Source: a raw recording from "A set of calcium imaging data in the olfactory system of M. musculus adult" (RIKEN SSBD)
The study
In vivo two-photon GCaMP imaging at several stages of the adult mouse olfactory system (sensory neurons, their axon terminals in glomeruli, mitral/tufted cells), comparing activity during nasal airflow and during odors at several dilutions.

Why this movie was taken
It is one trial of a concentration series that also includes 'Pna' (probably phenethylamine) dilutions and a blank. The mouse is tracheotomized, with artificial sniffing at one cycle per 0.6 s (inferred). The indicator is GCaMP3 in mitral/tufted cells (dendrites in glomeruli, inferred). Odor: octylamine 1:8100, inferred from the file label. Stimulus times are not recorded; onset at about 55 s is inferred from other sampled trials of the series, and the end is unknown. Both panels show the same 509 x 24 µm strip. Top: gray fluorescence. Bottom: dF/F against the mean of 48-53 s, blurred 4 µm; black no change, red +30%, yellow +80%, white +150% or more, blue -25%, cyan -50%. 207 frames, 0.106 s apart, each the mean of 3 scans, covering 48.0-69.8 s of a 73 s recording. No motion or bleaching correction, so drift can mimic change. No scale bar or clock.

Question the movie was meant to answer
Does fluorescence along the strip change during the trial, and if so where, when and in which direction?

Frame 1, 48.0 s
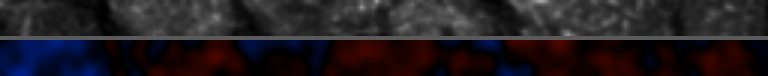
The strip crosses a row of olfactory bulb glomeruli, the neuropil balls where axons of sensory neurons expressing one odorant receptor converge on mitral and tufted cell dendrites. GCaMP3, inferred to be in those dendrites, brightens when calcium enters during synaptic excitation and spiking. The textured patches are probably glomerular tufts, and the dark oblique gaps between them the periglomerular borders or vessels, which carry little indicator.

Sensory axons release glutamate onto the tufts, while periglomerular and granule cells inhibit the same output neurons, so an odor can raise calcium in some glomeruli and lower it in others. Airflow alone can also drive the system, because many olfactory sensory neurons respond to mechanical pressure. Here a pump probably moves air through the nose every 0.6 s, and dilute octylamine, an amine, will test which glomeruli depart from that state.

The tufts are now at pre-odor rest, about 7 s before the inferred onset. Most patches sit slightly above their own 48-53 s mean, while the tuft at one end sits modestly below it. Because this frame belongs to the baseline, these differences are ongoing fluctuation, perhaps one phase of the airflow cycle, or slight tissue movement or noise; a single frame cannot separate them.

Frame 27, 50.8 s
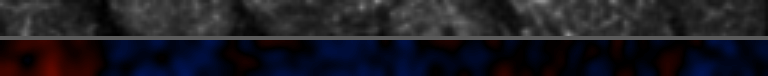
The glomeruli are still at pre-odor rest, but their calcium is rippling rather than steady. The second tuft and the two beside it rise and fall largely together: above their mean at 48.0 s, below it at 48.4 and 49.0 s, above at 49.4 and weakly at 49.8 s, then below again at 50.3 and 50.8 s. These highs and lows fall into separate phases of a 0.6 s cycle, which favors airflow drive over random noise. Probably each pulse excites sensory axons mechanically, and mitral/tufted dendrites partly clear calcium before the next.

The coarse-textured tuft further along ripples more weakly, while the first tuft follows about 0.1 s behind the second and is still about 5% above its mean at 50.8 s, when its neighbours have already fallen. Airflow coupling may therefore differ between glomeruli in strength and timing. The second tuft's dip at 49.0 s stops near its borders, as expected for glomerular activity, although pulsatile tissue movement in depth remains possible. None of this is a lasting change, so an odor response must exceed this ripple or outlast a cycle.

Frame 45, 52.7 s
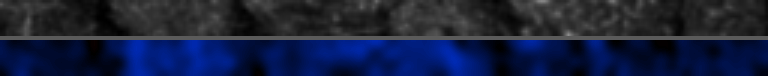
The glomeruli are still cycling before the odor, and the rhythm is now clear. The second tuft and its two neighbours rise above their mean at 51.1, 51.7 and 52.3 s and fall below it at 51.4, 52.0 and 52.7 s. This alternation fits the inferred 0.6 s airflow period and supports pulsatile drive, probably through pressure-sensitive sensory axons exciting mitral/tufted dendrites; in other work, airflow alone drives sensory axons in about half of the glomeruli (PMC13116878).

The current trough is one of the deepest, about 13% below the mean in the second tuft, and reaches nearly the whole strip. Coupling is uneven: the second tuft swings by about 11% each way, the first by about 5% and the coarse-textured one by only about 3%. The fall within about 0.3 s is brisk for GCaMP3, but the indicator could follow it if resting tone keeps calcium well above its floor. The tissue shifts sideways by only about 0.1 µm per cycle, so movement probably contributes little, though a small shift in depth is not excluded. With the odor not expected until about 55 s, this dip is not evidence of odor-evoked inhibition.

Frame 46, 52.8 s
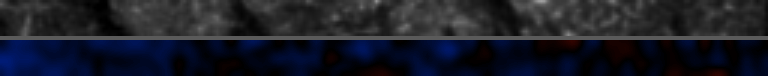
The glomeruli are coming out of the trough, as expected if the next airflow pulse is arriving. Within one frame the second tuft climbs from about 13% below its mean to within 3% of it, its neighbours follow, and the coarse-textured tuft edges above its mean in small patches. Probably sensory axons are releasing glutamate again and calcium is re-entering mitral/tufted dendrites. A rise over about 0.1 s is plausible for GCaMP3.

The first tuft does not share the recovery and stays about 6% below its mean, most clearly at its outer end. This fits the roughly 0.1 s delay seen in earlier cycles, as if its sensory axons or its local inhibition followed a later phase of each pulse. The dendritic texture keeps its place as the tufts brighten, so returning calcium explains the change better than moving tissue. The quick rebound confirms that the dip was transient, before the expected odor, and not sustained inhibition.

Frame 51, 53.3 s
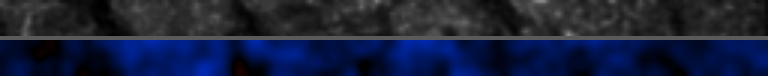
The glomeruli complete another airflow-like cycle, and the first tuft again runs late. The second tuft and its two neighbours rise above their mean at 52.9 and 53.0 s, return to it by 53.1 s and are about 10% below it at 53.3 s, 0.6 s after the last trough. The first tuft is still slightly low at 52.9 s, peaks at about +7% at 53.1 s and only falls back to slightly below its mean by 53.3 s.

This lag of about 0.1 s matches the earlier cycles, so glomeruli probably differ in their timing. Its sensory axons may respond later in each pulse, or local inhibition may delay its mitral/tufted cells; in other studies, glomeruli lock to different sniff phases. A uniform brightness artifact would not produce this order. The coarse-textured tuft barely joins the rise yet shares the dip. This remains pre-odor cycling.

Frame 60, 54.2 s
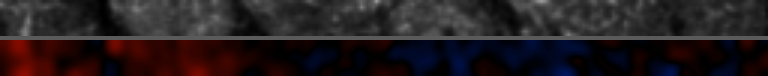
The glomeruli run through about one and a half more airflow-like cycles, still before the expected odor. Troughs at 53.3 and 53.9 s, 0.6 s apart, fit the pump period, and the second tuft and its two neighbours rise at 53.5 and again at 54.1 s.

The first tuft's lateness repeats. It is near its mean at 53.5 s and modestly above it at 53.6 s; in the next cycle it begins rising with the others but is strongest at 54.2 s, when the second is fading and the third and fourth are near or below their mean. Repetition makes a real phase difference likelier, probably from later sensory drive or local inhibition, though uneven pulsing movement could also repeat.

The coarse-textured tuft stays mostly at or below its mean even during its neighbours' rises, while the end tuft beyond it joins them. Its mitral/tufted dendrites may be weakly driven or inhibited by airflow, but slow focal drift could do the same. No tuft yet holds a response beyond one cycle.

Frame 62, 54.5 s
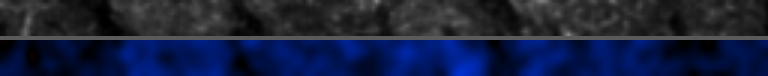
The glomeruli sink into another between-pulse trough, 0.6 s after the one at 53.9 s, as expected if sensory axons release less glutamate between airflow pulses and mitral/tufted dendrites clear calcium. The fall is staggered: the fourth tuft and part of the coarse-textured one are already slightly low at 54.2 s, the second drops from above to below its mean by 54.3 s, and the first stays high until then and dips only weakly at 54.5 s. The first tuft has now run late in cycle after cycle, which strengthens the case for a stable phase difference.

The second tuft loses about 11% within a single frame, a brisk fall that GCaMP3 could follow only if resting calcium tone holds it well above its floor. Much of the drop probably reflects the loss of that airflow-driven tone. The deepest loss lies at the fourth tuft's border, where a slight movement in depth could add to it, although the texture stays in place sideways. Because the dip keeps to the cycle and precedes the expected odor, it does not indicate odor-evoked inhibition.

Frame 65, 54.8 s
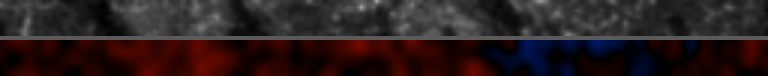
The glomeruli rise with the next airflow pulse, on schedule and still just before the expected odor. The second tuft leaves the trough first, reaching its mean in patches at 54.6 s and a clear peak at 54.7 s, 0.6 s after its rise at 54.1 s; the third and fourth tufts and the end tuft join it. Probably sensory axons release a new burst of glutamate and calcium re-enters mitral/tufted dendrites.

The first tuft is late again: still slightly low at 54.6 s, near its mean at 54.7 s, and above it at 54.8 s, when the second is already weakening. The coarse-textured tuft again largely misses the rise, with only its middle edging above its mean, so weak drive, inhibition or slow focal drift all remain possible.

The fourth tuft's border swings from the deepest loss to one of the stronger gains. Its texture does not visibly move, so strongly airflow-driven dendrites there are likelier than shifting tissue. Nothing yet exceeds the pre-odor ripple.

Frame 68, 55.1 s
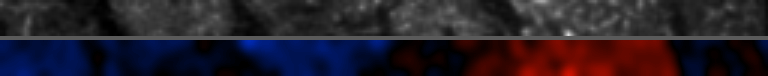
The coarse-textured glomerulus has broken from the shared rhythm, in what is probably the start of the octylamine response. Its tuft sits about 4% below its mean at 55.0 s, in the trough with the others, then rises to about +13% by 55.1 s, and to +20% or more at its brightest points, while the first three tufts stay low and the fourth is near its mean. Its sensory axons probably carry a receptor sensitive to this amine, so glutamate release and spiking drive calcium into its mitral/tufted dendrites. The same tuft also answers 'Pna' strongly in other trials, so its receptor may accept several amines.

Movement is a poor explanation: the dendritic texture brightens in place, including one bright spot, and the rise stops sharply at the far border. On the near side it spreads weakly across the dark gap, perhaps from out-of-focus dendrites. Weak airflow coupling evidently did not mean this tuft was unresponsive.

The timing matches the inferred onset, but one frame cannot show that the rise outlasts a cycle. The neighbours' dip is their usual trough, not lateral inhibition, and the first tuft again falls late.

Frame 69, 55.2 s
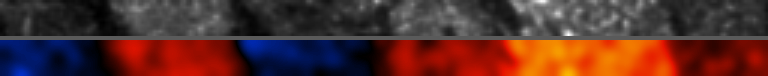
The octylamine response is probably strengthening and recruiting more glomeruli. The coarse-textured tuft climbs from about +13% to roughly +50% within one frame. Its texture brightens without obvious displacement, as expected if its sensory axons keep releasing glutamate and calcium accumulates in mitral/tufted dendrites faster than it is cleared. This well exceeds its weak pre-odor ripple.

The second tuft flips from slightly below its mean to around +20%, the fourth reaches almost as much and the end tuft about +13%. The next airflow pulse is due about now, so part of these gains may be the usual rhythm, which had not lifted the second tuft beyond about +13%. The third tuft, however, stays low although it normally rises with the second. That split follows glomerular borders, favoring receptor-specific odor drive over common movement. Inhibition may hold the third down, but it could simply be unresponsive or late, as the first usually is.

The weak spread across the gap at 55.1 s may have included the fourth tuft's own early response. Whether any rise outlasts a cycle remains open.

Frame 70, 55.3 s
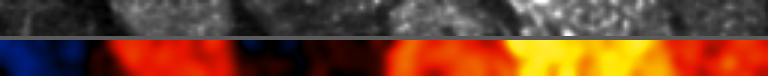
The octylamine response is probably still building, with calcium entering mitral/tufted dendrites faster than it is cleared. The coarse-textured tuft climbs from about +50% to around +75%, its third successive rise and far beyond its pre-odor ripple. Continued glutamate release from its sensory axons, plus the dendrites' own spiking, could sustain this.

The end tuft now joins clearly, going from about +13% to around +33%. Its gain is patchy and picks up again away from the coarse-textured neighbour, so stray light from that tuft cannot easily explain all of it. The fourth tuft doubles to roughly +40%, while the second gains less, from about +20% to +30%. This staggered order could reflect differing receptor sensitivity or local inhibition, but the airflow pulse due now probably adds to it.

The third tuft merely returns to about its mean and the first stays mostly low, late as usual. The third's recovery weakens the suggestion of inhibition at 55.2 s; delayed airflow drive would suffice.

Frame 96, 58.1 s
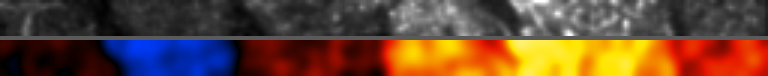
The octylamine response now outlasts several airflow cycles and diverges between glomeruli. The coarse-textured tuft peaks near +115% at 55.9-56.5 s, then eases in cycles to about +78% in the trough at 58.1 s. The fourth holds about +80% from 55.7 to 57.1 s before falling to +60%, and the end tuft peaks near +65% at 56.5 s and drops to about +30%. Repeated sensory glutamate release probably keeps refilling their dendrites with calcium while adaptation sets in. The third tuft rises from 55.8 s and reaches about +30% with each pulse. In a no-odor trial of the series the third, fourth, coarse-textured and end tufts also rise, later and to at most 20-40%, so flow switching or odor traces may add to these gains.

The second tuft reverses: about +34% at 55.7 s, it touches its mean at 56.1 s, rebounds to +16% at 56.4 s, then sinks pulse by pulse to nearly -20% by 58.1 s. The loss follows its borders with the texture in place and is absent without odor, so octylamine probably suppresses it. Weakened sensory glutamate release or direct interneuron inhibition could do this; elsewhere, most mitral/tufted suppression followed falling glutamate input (PMC8059884).

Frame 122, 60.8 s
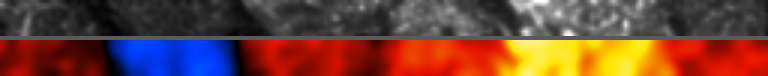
The second glomerulus is probably under sustained odor-evoked suppression. Its tuft stays about 15-25% below its mean, with its airflow ripple shrunk to less than half the pre-odor size; even its pulse peaks, such as 60.0 and 60.6 s, reach only about -16%. The deficit still follows its borders while neighbours brighten, which argues against whole-strip drift. A loss of both tone and rhythm suggests that sensory drive itself is weakened, by presynaptic inhibition or an odor block of its receptor, though interneuron inhibition of its mitral/tufted dendrites remains possible.

Excitation is diverging too. The fourth tuft eases from about +60% to +35%, and its pulses now peak about 0.1 s later than before odor. The coarse-textured tuft cycles strongly with the airflow, from troughs near +60% to peaks near +90%, and these peaks hardly decline. Each pulse is probably delivering octylamine to its sensory axons. Receptor adaptation, presynaptic inhibition or recruited interneurons could weaken the fourth; a simple loss of odor fits less well.

The third tuft also follows the airflow, falling from about +24% at 59.4 s to +5% at 59.8 s and returning to +23% at 60.1 s.

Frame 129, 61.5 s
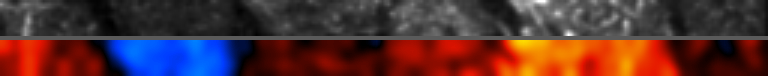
The excited glomeruli are losing calcium together, probably as the odor ends, just after the first tuft gives its strongest pulse so far. The coarse-textured tuft falls from about +86% at 61.2 s to +46% at 61.5 s, below its recent troughs near +57%; the fourth drops to about +20% and the end tuft to about +7%, their lowest since the response began. Responses in the other trials of this series, no-odor trial included, also change between about 61 and 62.5 s, which points to the end of a common stimulus period rather than adaptation in one glomerulus.

The first tuft sits near its mean at 61.0-61.1 s, jumps to about +30% at 61.3-61.4 s, and is still about +20% at 61.5 s. Its bright process, probably a dendrite, reaches about +40% without changing position, so calcium entry is likelier than movement. A change in flow or odor at switching, or release from inhibition, could have strengthened its response to this pulse. The second tuft ripples only slightly, between about -18% and -27%, so its suppression has not yet lifted.

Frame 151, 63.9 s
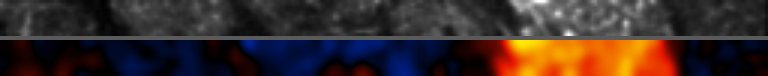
The second glomerulus is being released from suppression and regains its airflow rhythm. Its mitral/tufted tuft first sinks to about 32% below its mean at 62.2 s, with its ripple almost gone, then recovers pulse by pulse: peaks climb from -16% at 62.5 s to -2% at 63.1 s and +7% at 63.7 s, with troughs of -25% and -20% between, and it is falling again at 63.9 s. Its dim texture reappears within unchanged borders, so returning calcium is likelier than drift. Probably airflow-driven sensory input is effective again as presynaptic or other interneuron inhibition, or a direct odor block of that input, fades.

The excited neighbours lose their gains over the same seconds: the third, fourth and end tufts are at +13 to +19% at 62.0 s but close to their means by 63.4-63.9 s, and the first fades after 63.1 s. This joint return, at the time when responses in other trials also end, supports an end of the odor over adaptation. The coarse-textured tuft alone still cycles between roughly +40% and +70%. It falls to baseline within about two seconds in the no-odor and 'Pna' trials, so the persistence is particular to octylamine, perhaps a residue its receptor still detects.

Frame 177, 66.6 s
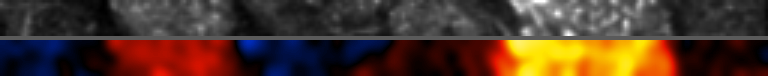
The second glomerulus has fully recovered its airflow-locked rhythm, and now overshoots. Its mitral/tufted tuft rises to about +13% at 64.3 s and +19% at 64.9 s, falls to roughly -8% at 65.2 s, a due trough, and reaches about +21% at 66.6 s; its peaks stand higher than before odor. Suppression has therefore lifted, probably because inhibition or an odor block of its sensory axons has faded, and a mild rebound may follow. The first tuft is slightly below its mean at 66.6 s while the second is high, matching its pre-odor lag.

The third tuft stays about 3-13% below its mean, even when the second is high, although it rose with the second before odor. Lingering inhibition or weakened sensory input could explain this; slow focal drift is also possible.

The coarse-textured tuft cycles between about +40% at 65.2 s and +70-75% at its peaks, around a steady average near +55%. Since the other glomeruli have returned to their rhythm, the odor has probably stopped and sensitive sensory axons may be detecting a residue; octylamine bound slowly to its receptor could act the same way.

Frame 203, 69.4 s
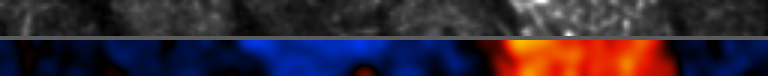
The glomeruli are in a split state near the end of the trial: most have returned to airflow-paced cycling, while the coarse-textured one stays excited. Its tuft swings between about +70% near due peaks, as at 67.9 and 68.4 s, and +35-40% in troughs at 67.0, 67.6 and 69.4 s. GCaMP3 should clear such a gain within a second or two, as this same tuft does in the 'Pna' trials, so its mitral/tufted dendrites probably still receive sensory glutamate with each pulse, from persisting octylamine or a residue.

The second tuft alternates between peaks of about +15 to +25% and slightly below its mean, so its recovery from suppression holds. The first is slightly raised at 68.0 s, when the fourth is low, and slightly low at 68.4 s, when the fourth is raised, consistent with its pre-odor lag.

The third tuft remains about 2-13% low, deepest in troughs. A fixed small spot at its far edge stays raised throughout, as expected if slight drift has changed which dendrites are in focus. The same spot stands out late in the no-odor trial too, so lasting inhibition is less certain.

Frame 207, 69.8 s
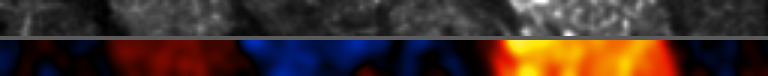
The glomeruli take one more airflow pulse as the movie ends, and the still-excited coarse-textured tuft now follows it. Its mitral/tufted dendrites stay near +40% through 69.5 s, gain clearly to about +56% at 69.6 s, reach nearly +70% at 69.7 s and ease to about +59% by 69.8 s. The second tuft swings from about -6% to +18% and back toward +11% over the same frames. Before odor the coarse-textured tuft barely joined this rhythm, with swings of about 3% each way against about 17% now, so each pulse probably delivers lingering octylamine to its sensory axons, on top of calcium not yet cleared.

The fourth tuft starts earliest, already at its mean by 69.5 s and about 7% above it at 69.6 s, and is slightly low again by 69.8 s. The first only reaches about its mean at 69.7 s, consistent with its lag, though this rise is weak.

The third tuft becomes less negative but never reaches its mean overall. Airflow may still drive it over a lowered level, from lasting inhibition or focal drift; this trial cannot decide which.

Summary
Sensory axons sharing one odorant receptor converge in a glomerulus and excite mitral/tufted dendrites, while local interneurons inhibit them. GCaMP3, inferred to be in those dendrites, reports the resulting calcium. From 48 to 55 s the glomeruli rippled every 0.6 s, by about 11% each way in the second and only 3% in the coarse-textured one, probably because each airflow pulse drove sensory axons; sideways movement was only about 0.1 µm. Near 55.1 s the coarse-textured glomerulus broke from this rhythm, probably responding to octylamine, and peaked near +115% at 55.9-56.5 s. The fourth reached about +85%, the end tuft +65% and the third, from 55.8 s, about +30%. The second rose to about +34% at 55.7 s, then sank, staying 15-25% below its mean for most of 58-61 s and reaching -32% at 62.2 s. The first gave one strong pulse of about +30% at 61.3-61.4 s. From about 61.5 s most gains fell together, probably as the odor ended, and by 63-64 s suppression had largely lifted. The second glomerulus regained its rhythm with a slight overshoot, the third stayed about 3-13% low, and the coarse-textured one still cycled between about +40% and +70% to the end. Detector offset is included, so these percentages are probably underestimates.

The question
Fluorescence changes, and this movie shows clearly where, when and in which direction. It rises longest in the coarse-textured glomerulus (55.1 s to the end) and more briefly in the fourth, end and third tufts; it falls in the second after a short rise. Frames at 55.2 and 61.5 s show both stages, against ripple at 48.0 and 53.3 s; 69.8 s shows the persistent excitation. Sharp glomerular borders and opposite signs argue against common drift. The cause is answered only partly. A no-odor trial of the same series keeps the ripple but also shows weaker, later rises (third to end tufts, at most about 20-40%), so flow switching or odor traces may contribute here; it shows neither the second tuft's suppression nor the lasting excitation. Stimulus times are inferred, and this is one trial. The third tuft's late loss could be focal drift.

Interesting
1. The second glomerulus is excited, then suppressed, then recovers its rhythm. Both its tone and its airflow ripple shrink, so octylamine may weaken its sensory glutamate input, through presynaptic inhibition or receptor block; interneurons may also inhibit its dendrites. In another study mitral/tufted suppression nearly always came with reduced glutamate signals (PMC8059884). I am fairly sure of the sequence, unsure of the mechanism. Imaging its sensory axon terminals, or blocking GABA receptors locally, would separate these.

2. The first glomerulus peaks about 0.1 s after the second in pre-odor cycles, and does so in the no-odor trial too, though the lag is smaller in the 'Pna' trials. Its sensory axons or local inhibition may set a later airflow phase. Confidence is moderate to good for the lag, low for its cause. Cycle averages with a calcium-insensitive red marker, at several pump rates, would test it.

3. The coarse-textured glomerulus barely joins the rhythm before odor but follows it strongly afterwards, still raised at 69.8 s around a steady average near +55%. In the 'Pna' trials it peaks as high yet returns to baseline within about two seconds of the end, so slow indicator clearance is not the reason. Residual octylamine may be delivered with each pulse or held at the receptor. The persistence is clear, its cause a guess. A photoionization detector, longer recordings and pausing the pump after odor would help.

